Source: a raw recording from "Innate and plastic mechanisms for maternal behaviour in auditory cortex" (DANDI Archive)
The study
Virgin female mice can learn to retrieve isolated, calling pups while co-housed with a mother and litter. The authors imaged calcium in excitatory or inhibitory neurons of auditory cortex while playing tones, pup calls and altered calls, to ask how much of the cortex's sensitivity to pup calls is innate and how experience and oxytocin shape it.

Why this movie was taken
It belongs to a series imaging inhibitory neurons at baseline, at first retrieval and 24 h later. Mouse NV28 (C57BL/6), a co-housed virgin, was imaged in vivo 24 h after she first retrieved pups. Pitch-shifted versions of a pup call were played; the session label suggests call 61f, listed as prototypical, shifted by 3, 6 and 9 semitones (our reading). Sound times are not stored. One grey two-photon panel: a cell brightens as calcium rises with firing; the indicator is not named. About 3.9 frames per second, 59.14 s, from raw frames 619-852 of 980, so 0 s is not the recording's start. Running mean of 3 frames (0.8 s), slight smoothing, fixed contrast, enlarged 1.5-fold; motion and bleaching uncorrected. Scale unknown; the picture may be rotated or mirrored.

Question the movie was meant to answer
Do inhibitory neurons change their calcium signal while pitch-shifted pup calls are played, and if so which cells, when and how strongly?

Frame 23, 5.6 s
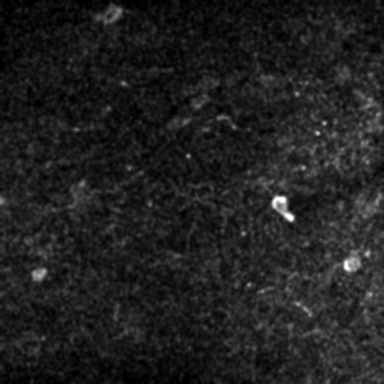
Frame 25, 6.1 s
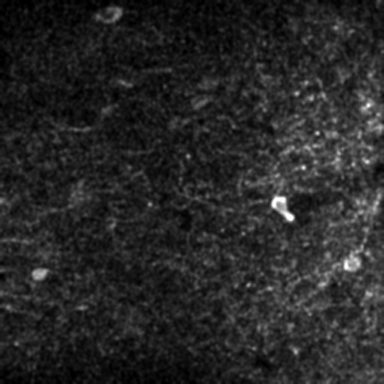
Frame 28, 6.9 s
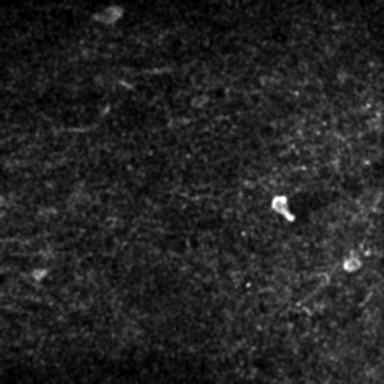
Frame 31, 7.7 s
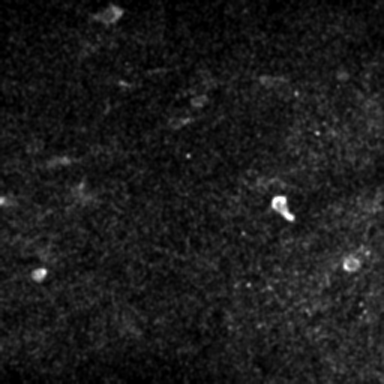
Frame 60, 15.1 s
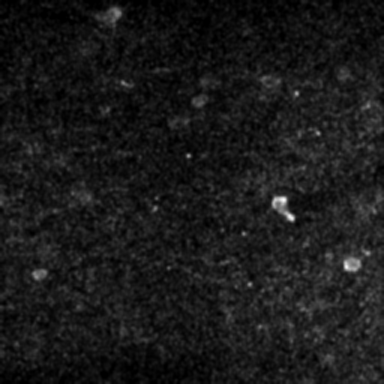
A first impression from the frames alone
The main neuropil rises fall on a clock of about 10.2 s (40 frames), which may reveal the missing sound schedule. The notes treat each neuropil rise as unassigned. Their times are regular: 6.4, 16.6-17, 26.6, 37.1 and 57.3 s, with steps near 10, 10, 10.5 and 20 s (two steps). If the clip starts at raw frame 619, the rises begin close to raw frames 640, 680, 720, 760 and 840, all multiples of 40. Spontaneous arousal would not be expected to keep this spacing. A sound every 40 frames would, so these may be stimulus-locked inhibitory responses or sound-triggered startle. The 16.6 s rise is weak and broad. Weaker rises near 10.2, 18.4-18.9 and 40 s lie off the clock, and five events chosen after viewing are few. The times come from the frames and notes; the stimulus schedule is inference.

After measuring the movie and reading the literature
Two mice's cortex brightens on one 40-frame clock
In 2 of 6 recordings, from two different mice hearing pitch-shifted pup calls, the fibre mesh of inhibitory neurons in auditory cortex brightened after every 40th frame (about 10 s; 12 of 12 slots), which probably marks the unrecorded sounds, although hearing and sound-triggered flinching cannot be told apart.

What cannot be tested comes first: no sound times are stored, no silent recording was offered, the animals were not filmed, and the source paper could not be opened. That the clock below is the sound is inference.

The first reader saw the diffuse glow of inhibitory processes in mouse NV28 brighten about every 10 s. The pixels agree. The strongest rises (dF/F 0.44-0.66) peak at raw frames 645, 724, 765 and 845, with weak ones at 685 and 806, so 6 of 6 multiples of 40 have a peak three to six frames later. Alone, this clip is only fairly strong evidence. Four of nine sizeable peaks are off the clock, and with period left free p runs from 0.0004 to 0.16, depending on the range and on how far the four strong rises are allowed to count.

The decisive test was another mouse. NV25's clip starts at a different frame, yet 6 of 6 of its slots peak at the same period and phase; none of 4000 shuffles matched it. Two animals would not share spontaneous arousal by frame count. Recording lengths are all 40n+20 frames, as a frame-counted protocol would give. The three-frame averaging cannot make such a clock, nor can the choice of excerpt align two mice.

The claim covers those two movies. Of five sister movies, one repeats the clock, one is equivocal and three, including NV28's other pitch session, do not. Weak responses or another schedule could hide there: an added signal ranked first only at 0.4 dF/F in 833 and never in 771.

The cause of the rise is not settled. In NV28 the image moves more at the slots than at other times (p=0.01), and larger movement goes with larger rises (r=0.89, six trials; 0.87, five trials in NV25). A sound-triggered flinch is therefore a live rival, and such twitches are known. Against it as the sole cause, equally large off-clock movements bring no brightening, NV25 does not move more at its slots, and two of its rises come with almost no shift.

Rise size seems to repeat every third slot, and the session label names three pitch shifts. With two rounds each this is only suggestive (p 0.13 and 0.07), and response maps give it little support in NV28.

Stimulus-driven neuropil is ordinary (PMC5519560). What remains is practical: sound times for these two recordings can probably be restored.

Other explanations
1. Sound-triggered startle or movement (0.28 as main cause; would still make the clock the sound). For: in NV28 image displacement at the six slots averages 0.66 px against 0.38 px at all times (p=0.01), and its size correlates with the rise, r=0.89 over 6 trials; r=0.87 over 5 in NV25. Against: the three off-clock shifts of 0.6 px or more in NV28 bring steps of 0.0, -0.14 and 0.0, and the two in NV25 bring -0.55 (decay of a rise) and 0.0; in NV25 displacement is not larger at slots (p=0.25), and two rises come with shifts of 0.2 and 0.1 px (trials 520, 560); a displacement model does not predict held-out trials (R2 -0.25 in both). Small face movements need not shift the image, so this stays open.
2. Regular spontaneous arousal (<0.03). Against: same period and phase in a second mouse.
3. Focus shift or display artefact (<0.03). Against: rises last about 8-10 frames, fine processes brighten in place, bright somata do not all follow; off-clock shifts of equal size do not brighten the field.
4. Splice or scanner restart every 40 frames (<0.03). Against: frame differences at multiples of 40 are ordinary in both clocked movies (z -0.8 to +0.6).
5. Averaging or excerpting (<0.02). The 3-frame mean blurs timing by about a frame but cannot set a 40-frame period: autocorrelated noise passed through it reached the main movie's regularity in 3 of 300 runs. The clip is 234 of 980 frames; a choice of busy frames cannot align two mice to the same count.
6. Non-auditory cue locked to the trigger, such as equipment noise (about 0.03). Against: it should be alike in all slots and sessions.

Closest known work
Nearest: PMC5519560 (opened): visually evoked neuropil in mouse V1, strongly modulated, more reliable than nearby somata, coherent over at least 200 um. Same: stimulus-driven, field-wide neuropil. Differs: vision, not restricted to inhibitory processes, stimulus times known. Left as new: only the recovery of a missing 40-frame schedule from two archived recordings.
PMC13326863 (opened): tone-triggered whisker and body twitches and their effect on mouse auditory cortex. Same: the startle rival. Differs: filmed behaviour, tones.
PMC9905016 (opened): sound-evoked V1 activity predicted by small sound-elicited movements. Differs: V1.
PMC11538960 (opened): two-photon auditory-cortex responses to vocal syllables at a 5 s interval. Differs: developing mice, neuropil subtracted.
PMC8387235 (opened): same co-housing paradigm, photometry of pup-call signals in virgin auditory cortex. Differs: bulk signal, not inhibitory neurons.
PMC13321355 (opened): pup-call responses by whole-brain c-Fos; cites the source paper.
PMC5830453, PMC5253927: seen in searches only, not opened.

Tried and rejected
- Clock in the other four movies at fixed period and phase: p 0.81, 0.55, 0.11, 0.61; free period 25-70 also finds no other clock there (p 0.06 or more).
- Folding displacement speed at 40 frames: p 0.17 in main, 0.48 or higher in the other five. The later slot-based displacement test did come out positive in NV28 (p=0.01) and replaces it.
- Repeat of tile maps at lag 120 frames: phase 0 ranks only 6th of 40 in main (r 0.10) and 2nd in NV25; for soma-like spots 3rd and 7th. This does not support the three-slot cycle at map level. Unregistered difference maps repeat well in NV25's strong slot (r 0.81), but in main same-slot correlations (0.50, 0.12, 0.52) do not exceed those between its strong slots (0.50-0.55).
- Splice check: nothing in the clocked movies; frame differences up to z 3.4 in 771 were not followed up.
- Assigning 3, 6 and 9 semitones to slots: not possible.

